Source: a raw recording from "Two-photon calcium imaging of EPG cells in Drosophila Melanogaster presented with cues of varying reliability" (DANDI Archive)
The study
The authors image EPG neurons, the head-direction (compass) cells of the Drosophila central complex, in head-fixed flies walking on an air-supported ball. They ask how cue reliability shapes the head-direction signal and how cues are combined and learned.

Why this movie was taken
It is one of many recordings across flies given a bright stripe and/or wind as direction cues. Here an adult female (fly 49, 60D05/GCaMP7f) is early in a session, before any conflict between cues. Cues are closed loop, moving with the fly's own turns: wind alone until 19.8 s (end of a 589 s block), then bright stripe alone. Heading on the ball was recorded: mostly back-and-forth turns until about 39 s, then a net turn of about 340 degrees in one direction by 46.5 s, then smaller turns. Two-photon; GCaMP7f brightens with calcium. The protocerebral bridge runs across the frame; each half maps the full circle of directions. Top: fluorescence. Bottom: same view, rise above each pixel's 20th percentile in this clip; leftover brain movement also shows. Each frame averages 12 planes and 3 volumes, about 0.33 s apart, 0 to 59.47 s, so depth and fast changes are lost. Motion-corrected, smoothed, rotated, possibly mirrored. Scale not recorded.

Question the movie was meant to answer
Where in the bridge are EPG neurons active over time, and does this change with the fly's turning or with the cue switch?

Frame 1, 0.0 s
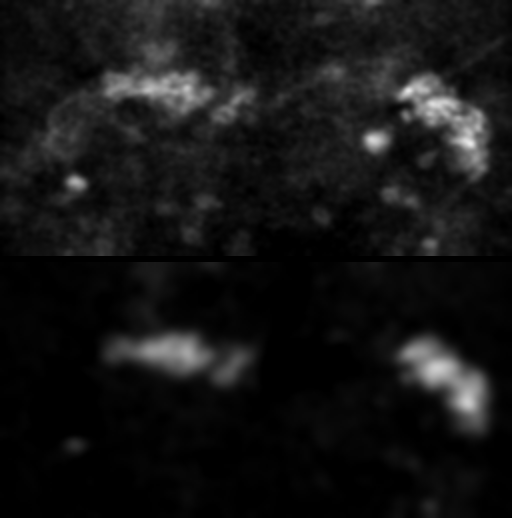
EPG neurons form the fly's compass. Each collects input in one wedge of the ellipsoid body and sends its axon to one glomerulus of the protocerebral bridge. From other work, recurrent excitation and broad inhibition keep one group of neighbours active, a "bump" whose position tracks heading. Turning signals push the bump around, and sensory cues such as a visual landmark or wind anchor it. Because each half of the bridge maps the full circle, one heading should give two bumps that travel the same way along the bridge. GCaMP7f reports calcium in these neurons, so it follows their firing with a lag. The recording asks whether the bumps move with the fly's turns, and whether replacing wind with a stripe shifts or reshapes them.

Now, with wind as the only cue, the compass holds a definite heading estimate. EPG axons are active in the middle-to-inner glomeruli of one half and the outer glomeruli of the other, while the first half's outer arm and the bridge near the midline stay dim. That offset is what two copies of one bump predict. The compact spots below the bridge are probably EPG cell bodies. One frame cannot show whether the bump is tracking turns.

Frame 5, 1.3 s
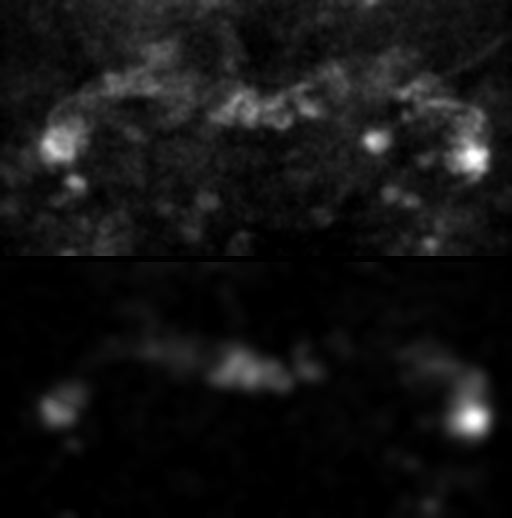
The compass is updating its heading estimate. Both bumps have travelled the same way along the bridge, as expected for two copies of one ring. In the first half, EPG activity leaves the middle glomeruli and gathers next to the midline; in the other half, it drains from the outer arm into the outermost tip. The first half's outer tip, dim before, lights up by 1.0 s, and by 1.3 s activity reaches the other half's innermost glomeruli. This is the wrap-around: cells at opposite ends of one half are neighbours on the ring, so a bump leaving one end re-enters at the other.

The cue has not changed, but the fly has. Its recorded heading swings about 60 degrees by 1.5 s, and the bumps travel about 70 degrees around the ring, so a turn almost certainly drove this. In other work, PEN neurons carry turning signals that push the bump around (PMC5440168). The fading trail probably mixes falling firing with slow calcium and GCaMP7f decay, so the bump looks broader while moving.

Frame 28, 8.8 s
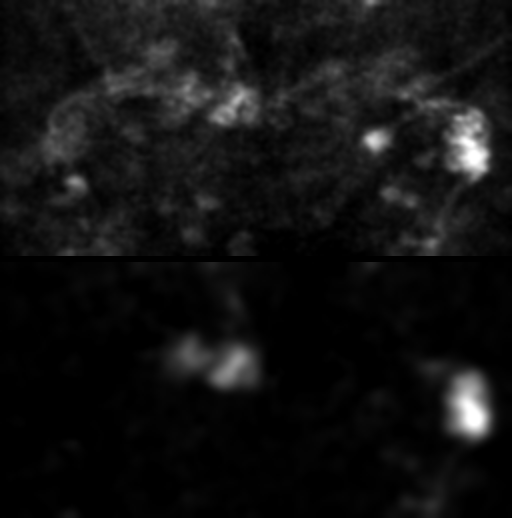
The compass holds one heading for about four seconds, then briefly steps onward and reverses. From 1.3 to 5.2 s, EPG activity stays next to the midline in the first half and in the outermost tip of the other. The trail in the first half's middle glomeruli fades by about 3.9 s while the bump persists. This supports reading the trail as decaying firing and calcium, and the bump as ongoing activity, which recurrent excitation probably sustains with wind as its anchor.

At 5.9 s the first half's outer tip and the other half's innermost glomeruli brighten together, a small further step that is already subsiding at 6.2 s. By 7.5 s both have dimmed, and EPG neurons are recruited on the opposite flank of each bump: farther from the midline in the first half, and up the outer arm in the other. At 8.8 s the bumps are compact and part-way back toward their starting places. The recorded heading turns back toward its starting value over the same seconds, so the fly's reversal, with PEN input probably reversing too, explains the return.

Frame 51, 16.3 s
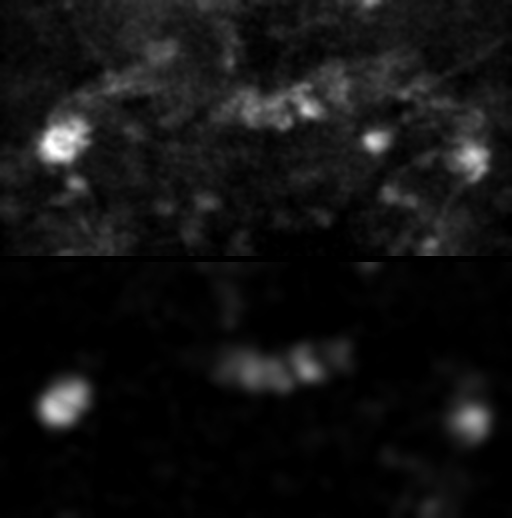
The compass finishes its backward swing, returns to its resting heading, holds it for about five seconds, then steps onward around the ring, still with wind as its only cue. At 9.1-9.5 s EPG neurons fire in the first half's middle glomeruli and farther up the other half's outer arm, close to where the bumps began, just as the recorded heading comes back near its starting value. By 10.1 s the bumps are again next to the midline in the first half and in the outermost tip of the other, and until 15.0 s only their flanks wax and wane. A small backward lean at 13.4 s, matching a recorded turn of about 30 degrees, gives way at 13.7 s to faint signal in the first half's outer tip, which is gone by 15.0 s.

By 16.3 s the step is much larger. EPG neurons in the first half's outer tip fire strongly and the other half's innermost glomeruli brighten, while the previously active sites dim. Each half now looks active at both ends, but these ends are ring neighbours, so this is one bump per half straddling the wrap-around point, probably broadened by calcium decay. The direction matches the 1.3 s shift, and the cue switch is still to come. A brief turn relayed by PEN neurons is the likely driver, although heading was sampled only every 1.5 s and shows no net turn here.

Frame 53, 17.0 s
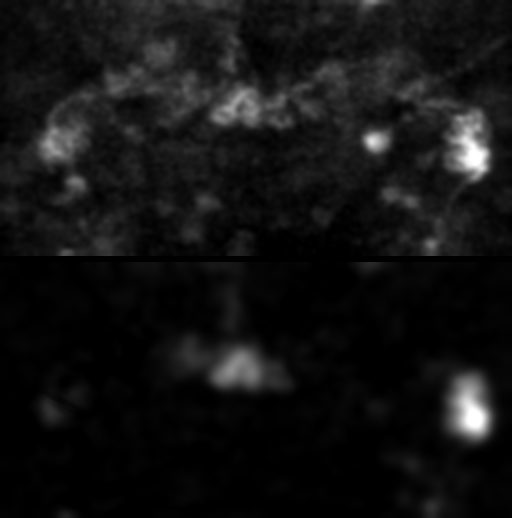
The compass reverses quickly, undoing the step it had just taken around the ring. Within about 0.7 s, EPG activity in the first half's outer tip falls almost to its resting level and the other half's innermost glomeruli dim. Activity rises instead next to the midline in the first half and at the outermost tip of the other. Both bumps have crossed back over the wrap-around point together, as two copies of one heading estimate should.

They also begin to spread past the old resting place: EPG axons light faintly in the first half's middle glomeruli and strongly up the other half's outer arm. With wind still the only cue, a turn in the opposite direction is the likely cause, with PEN drive reversing and inhibition silencing the cells left behind.

The outer tip's rapid loss suggests that the slower trail after 1.3 s was not just calcium and indicator decay; some of those cells probably kept firing.

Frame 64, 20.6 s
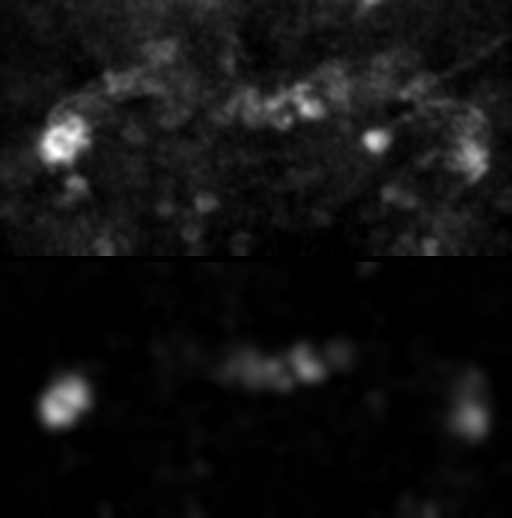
The compass steps onward around the ring just as the stripe replaces the wind. Before that, the heading estimate only wavers: at 18.3 s the first half's outer tip brightens slightly, then by 19.0-19.3 s it falls silent as EPG neurons in that half's middle glomeruli are recruited, a small swing back.

By 19.9 s this reverses, and by 20.6 s the step is large. EPG axons fire strongly in the first half's outer tip and brighten in the other half's innermost glomeruli, while the first half's midline end and the other half's outer arm dim. Both bumps again straddle the wrap-around point, so the two copies still agree.

The fly itself turned here: its recorded heading moves about 80 degrees in the onward direction between 19.5 and 21.0 s. A turn, relayed by PEN neurons, is therefore enough to start the step, and a similar step occurred at 16.3 s with wind alone. The stripe could still add a pull of its own, but that would show only as bump movement beyond what the turn explains.

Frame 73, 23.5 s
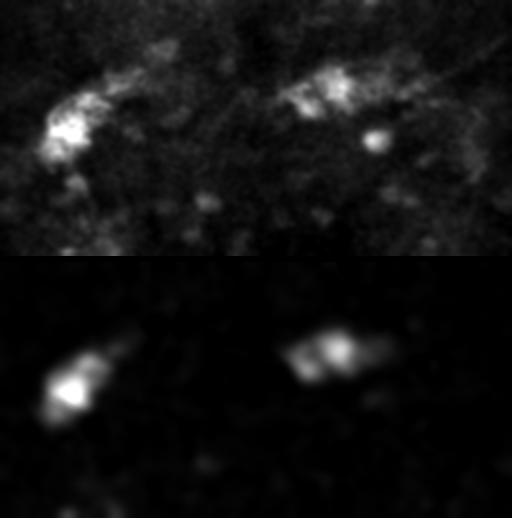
The compass completes the step that straddled the wrap-around point, holds there, then creeps further the same way under the stripe. From 20.9 to 22.2 s, EPG activity at the first half's midline end and the other half's outermost tip fades almost to rest. This leaves one compact bump per half, in the first half's outer tip and the other half's innermost glomeruli. Broad inhibition probably silences the old sites, with calcium decay prolonging their fade.

From about 22.5 s both bumps advance together. In the first half, EPG axons light up the outer arm as the extreme tip dims; in the other, activity reaches away from the midline.

Unlike the 16.3 s step, this one is not undone within a second, and neither is the turn: the fly's recorded heading stays at its new value from 21.0 to 22.5 s. The hold therefore needs no special pull from the stripe. But the bumps travelled about 105 degrees for a recorded turn of about 80, so they now sit somewhat farther onward relative to heading than they did under wind. The extra 25 degrees is within what heading samples 1.5 s apart could miss.

The first half's tip looks brighter than the old midline site, but measured against its own resting level it rises no more, so labelling or depth explains this better than stronger visual drive.

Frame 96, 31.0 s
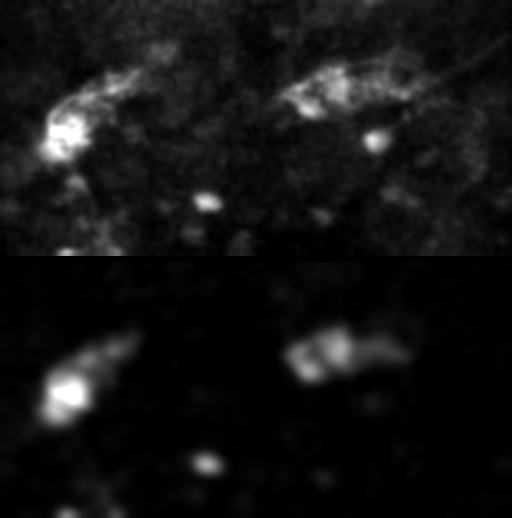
The compass rocks around its new heading estimate under the stripe. It first leans far onward: by 24.2 s the first half's outer arm and the other half's middle glomeruli are strongly active. By 25.8 s the bumps have eased back to the first half's extreme outer tip and the other half's innermost glomeruli. They lean onward at 26.8 s, ease back by 27.8 s, lean again from 28.4 to 30.4 s, and have largely returned at 31.0 s. The two copies rock together, and the larger swings follow the recorded heading, which turns onward by 24.0 s, back by about 90 degrees at 25.5 s, then onward again to 30.0 s. PEN neurons probably relay these turns.

The match is not exact. At 25.5 s the fly is back within about 20 degrees of its wind-period heading, yet EPG neurons at the wind-period resting sites stay nearly silent and the bumps remain well onward of them. This is the first good sign that the offset between bump and heading has shifted, although the compass might simply have lagged a quick turn.

One probable EPG cell body below the first half's inner glomeruli brightens with each onward lean and is still bright at 31.0 s as the bumps swing back. Somatic calcium probably builds up slowly as its neuron fires within the bump, although a small depth shift could contribute.

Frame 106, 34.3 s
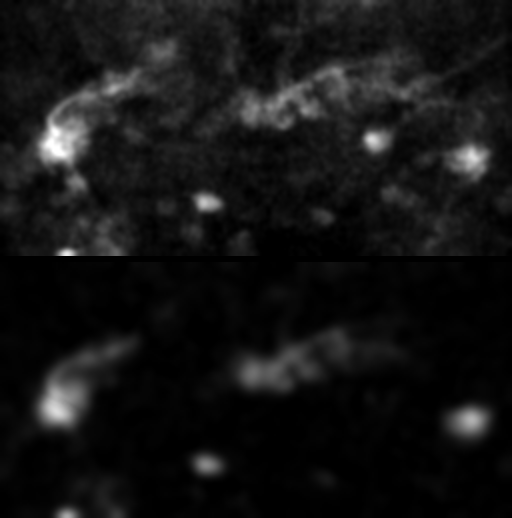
The compass rocks around its stripe-period heading, then swings back across the wrap-around point. At 31.7-32.0 s and again at 33.3-33.7 s, EPG activity leans up the first half's outer arm and away from the midline in the other half, with a return between at 32.7 s.

By 34.3 s, within about 0.7 s, EPG axons light up at the first half's midline end and the other half's outermost tip, the wind-period resting sites. The first half's remaining activity shifts to its extreme outer tip and the other half's inner glomeruli dim. Each half therefore holds one bump straddling ring neighbours, probably dimmer because it is spread out and blurred by averaging while moving. The recorded heading turns back by about 60 degrees between 33.0 and 34.5 s, so a reversed turn, relayed by PEN neurons, is the likely driver.

The stripe has not pinned the bump, which follows the fly's turns. But the return is only partial. The fly is now within about 10 degrees of the heading it held for much of the wind period, when the first half's outer tip was weak or silent and the other half's outermost tip strong. Here that balance is reversed. The second such mismatch strengthens the case that the offset between bump and heading has moved onward since the switch.

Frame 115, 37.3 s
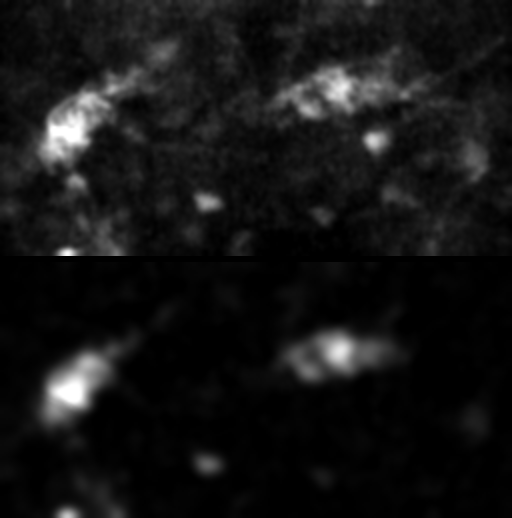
The compass swings quickly to and fro across the wrap-around point under the stripe, ending beyond it. By 35.3 s, EPG activity at the other half's outermost tip falls almost to rest, while the first half's outer tip and the other half's inner glomeruli strengthen. By 36.3 s this reverses: the outermost tip peaks, the first half's outer tip dims, and activity retreats to that half's midline end. Within another second both bumps sweep onward, up the first half's outer arm and away from the midline in the other half.

The two copies move together, and the cue type does not change. The final sweep, about 80 degrees, accompanies a recorded turn of about 105 degrees between 36.0 and 37.5 s, so turning relayed by PEN neurons is the likely driver. The stripe probably keeps the estimate aligned with each turn, but does not hold the bump at one place.

At 36.3 s the outermost tip far outshines the first half's midline end, although both represent about the same heading. Relative to each site's own range, however, the midline end is the more strongly active of the two. This favours differences in labelling or depth between glomeruli over stripe-driven changes in bump strength.

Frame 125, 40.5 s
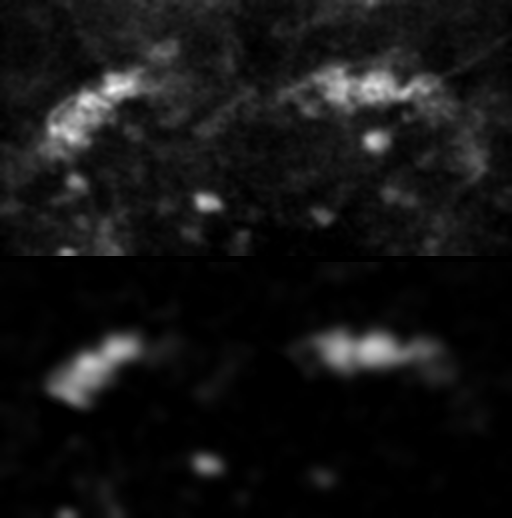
The compass swings back across the wrap-around point and recovers, then starts a larger advance around the ring. Both bumps hold almost still until 38.2 s. At 38.9 s EPG axons light up at the first half's midline end and the other half's outermost tip while the existing bumps dim, but by 39.5 s this is almost undone, as a brief to-and-fro turn would do.

Between 39.9 and 40.5 s both bumps sweep onward. In the first half, the extreme outer tip falls quiet and activity moves up the arm toward the middle glomeruli. In the other half, the innermost glomeruli dim and activity spreads to the start of the outer arm. This is the farthest onward they have gone under the stripe.

The timing matches the start of the recorded one-way turn, which is stronger evidence that turning moves the bump. PEN neurons probably provide a sustained push in one direction, with the stripe's motion reinforcing it. If the estimate follows heading, both bumps should keep going nearly full circle.

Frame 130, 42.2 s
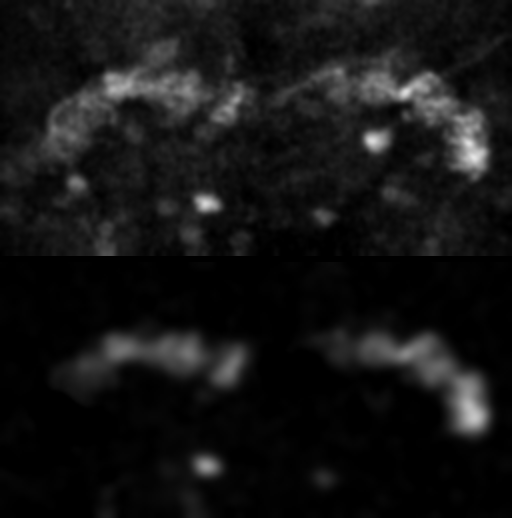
The compass hesitates, then jumps onward, carrying the heading estimate about halfway around the ring from where the sweep began. Through 41.2 s the bumps edge forward, but by 41.5 s they are back near where they were at 40.5 s. They advance again by 41.8 s, and within the next 0.3 s EPG axons light up through the first half's middle glomeruli toward its midline end, and along the other half's outer arm to its outermost tip, where signal is strongest. The sites behind them dim. The recorded heading has turned about 145 degrees since 39.0 s, a similar amount.

The leading edge of each bump is now reaching the old wind-period sites, but by the long way round: the intermediate glomeruli are lit and the first half's outer tip stays dim, unlike the earlier swings back across the wrap-around point. This supports the prediction that a sustained turn, probably relayed by PEN neurons, will drive the bump around the circle. Each bump looks stretched, probably because fast travel is blurred by averaging and calcium decay.

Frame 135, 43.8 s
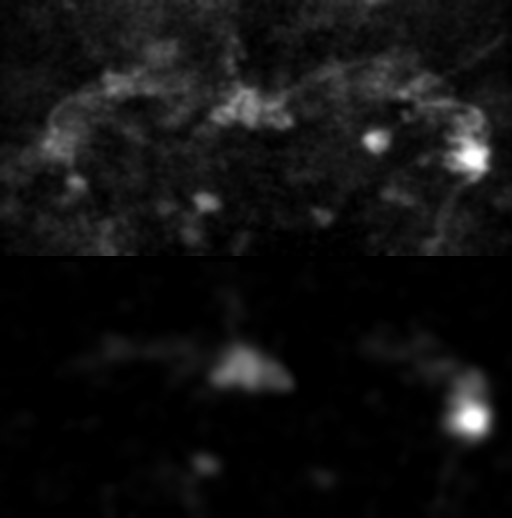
The compass keeps carrying its heading estimate onward at a steady pace. EPG activity behind the bumps drains away over about 1.3 s, from the first half's middle glomeruli and the other half's outer arm, where the sites nearer the midline fade first. Signal concentrates at the first half's midline end and the other half's outermost tip. The stretched bumps at 42.2 s were therefore partly a trail, and broad inhibition probably quiets those cells while calcium and GCaMP7f decay slowly.

From 42.8 s EPG axons also light up progressively in the other half's innermost glomeruli, just across the midline, so that half's bump has begun to wrap around. The first half's outer tip should follow but has barely risen. The bumps advance by about 75 degrees in this interval, while the recorded heading turns about 100 degrees from 42.0 to 43.5 s. The continuing one-way turn, probably relayed by PEN neurons with the stripe moving along, fits this advance.

A thin process below the outermost tip brightens too, probably a neurite of strongly active EPG cells. The probable cell body below the first half's inner glomeruli dims gradually, perhaps because its neuron has dropped out of the bump.

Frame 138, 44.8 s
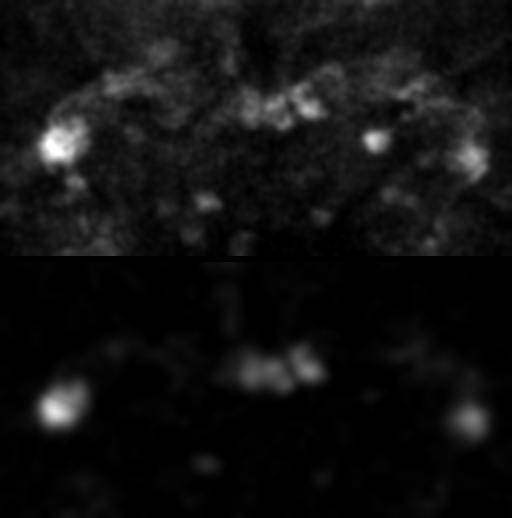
The compass carries its heading estimate across the wrap-around point, closing nearly a full lap of the ring. The first half's outer tip, which had lagged behind, starts to fire by 44.1 s and is the strongest site by 44.8 s. In the other half, EPG activity reaches farther from the midline, while the outermost tip dims mainly after 44.1 s and the first half's midline end fades more gradually. Each half again holds one bump straddling ring neighbours.

The bumps are returning to their sites before the sweep by continuing onward, as the prediction required for a recorded turn of about 340 degrees. PEN drive probably keeps pushing them, with the stripe's motion agreeing. The first half's late crossing fits the anatomy: in other work, alternate wedges of the ring project to the two halves, so their maps are shifted by one wedge, or 22.5 degrees (PMC9477501), and the other half's innermost glomerulus comes before the first half's outer tip on this path.

The thin process below the outermost tip dims with it, supporting an EPG neurite.

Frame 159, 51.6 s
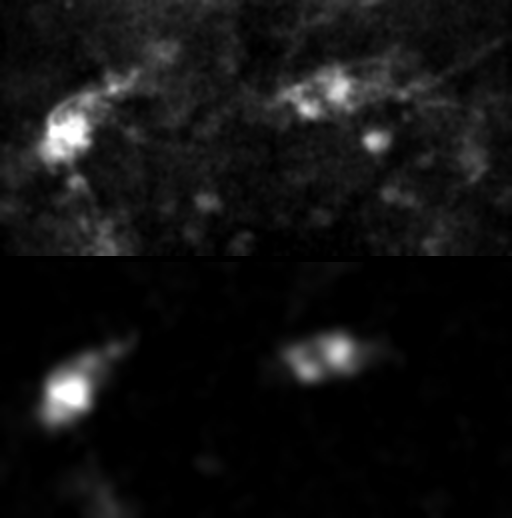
The compass finishes its lap and goes back to rocking around the heading it held before the sweep. At 45.7 s the bumps briefly slip back, with EPG activity rising in the other half's outermost tip and falling in the first half's outer tip. By 47.1 s they have crossed the wrap-around point, leaving compact bumps in the first half's outer tip and the other half's innermost glomeruli. They swing back again by 48.0 s, are onward by 49.3 s, partly back at 50.0 s, then farther onward at 51.6 s, as EPG axons light up the base of the first half's outer arm.

Between 39.0 and 46.5 s the fly turned about 340 degrees and the bumps travelled about 350, so the heading estimate kept a nearly stable offset through the lap. The swing at 48.0 s coincides with a recorded backward turn of about 70 degrees, undone by 49.5 s. PEN neurons probably relay such turns while the stripe corrects drift.

In the 48.0 s swing the first half's outer tip dims while the other half's innermost glomeruli stay lit, the mirror of the order in which they lit on the way onward. A fixed shift between the two halves' maps predicts this.

Faint signal below the first half's outer tip rises when that tip is bright, probably from EPG neurites.

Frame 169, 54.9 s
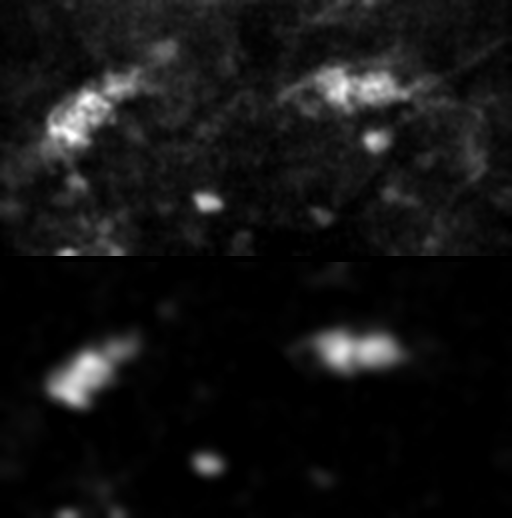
The compass slips back toward the wrap-around point, then advances and holds a position farther around the ring. At 52.3-52.6 s EPG activity concentrates in the first half's extreme outer tip. In the other half it retreats toward the midline, and the outermost tip glows faintly, as expected when the bump's edge reaches that ring neighbour. By 53.3 s this is undone. By 53.9 s both bumps have moved onward: EPG axons fire along the first half's outer arm, while the other half's innermost glomeruli dim and activity shifts away from the midline. They stay there through 54.9 s.

The site resembles the start of the large sweep near 40.5 s, but here the advance stops. A recorded turn of about 100 degrees between 52.5 and 54.0 s accompanies the advance, which covers about 70 degrees, so PEN neurons probably relay this turn too.

The probable EPG cell body below the first half's inner glomeruli brightens with the advance and keeps rising, so its neuron has probably joined the bump again. The faint signal below the first half's tip weakens as that tip dims, supporting EPG neurites.

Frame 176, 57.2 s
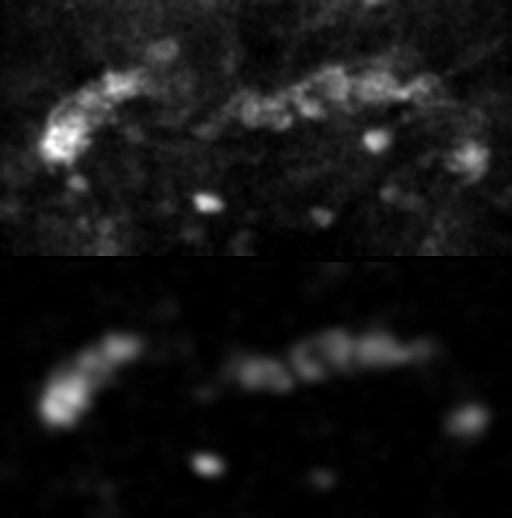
The compass edges onward, holds for well over a second, then swings abruptly back across the wrap-around point. By 55.2 s EPG activity reaches farther up the first half's outer arm and toward the other half's outer arm, and both bumps stay there through 56.9 s.

The fly's recorded heading does not match this hold. By 55.5 s it has already turned back about 40 degrees from its value at 54.0 s, and by 57.0 s about 85 degrees, while the bumps stay onward until 56.9 s. The estimate therefore seems to lag the fly and then catch up, unless quick turns between the samples hide a closer match.

By the next frame, EPG axons light up at the first half's midline end and the other half's outermost tip, while activity in the first half concentrates in its extreme outer tip. The first half's middle glomeruli stay dark, so the bumps went back the short way rather than completing another lap. Signal left in the first half's arm and the other half's middle glomeruli is probably a calcium trail, blurred by averaging. A quick reversed turn, relayed by PEN neurons, or a delayed correction by the stripe could have driven the jump.

The probable cell body below the first half's inner glomeruli stays bright despite the swing, consistent with slow somatic calcium.

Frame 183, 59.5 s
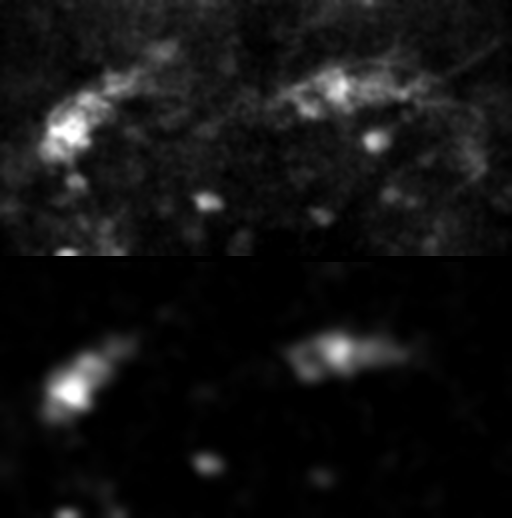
The compass undoes its backward swing within about half a second, dips back once more, then steps onward again. At 57.5 s EPG activity lingers at the wrap-around sites while the other half's middle glomeruli fade, supporting the reading of that signal as a calcium trail. By 57.8 s the other half's outermost tip and the first half's midline end have dimmed together, leaving compact bumps in the first half's outer tip and the other half's inner glomeruli. At 58.5 s both wrap-around sites brighten again and the bumps broaden, a brief backward dip gone by 59.1 s. By 59.5 s both advance: activity leaves the first half's extreme tip for its outer arm, and shifts away from the midline in the other half.

Small to-and-fro turns, relayed by PEN neurons, remain the likely driver. Across the clip, the two bumps travel together under either cue. Their movements follow the recorded turns, in the near-full lap and in most of the smaller swings. Relative to heading, however, they sit about 50 degrees farther onward under the stripe than under wind, so the cue switch probably moved the compass's offset, although slow drift could do the same.

The probable cell body below the first half's inner glomeruli now dims gradually, lagging the swing, consistent with slow somatic calcium.

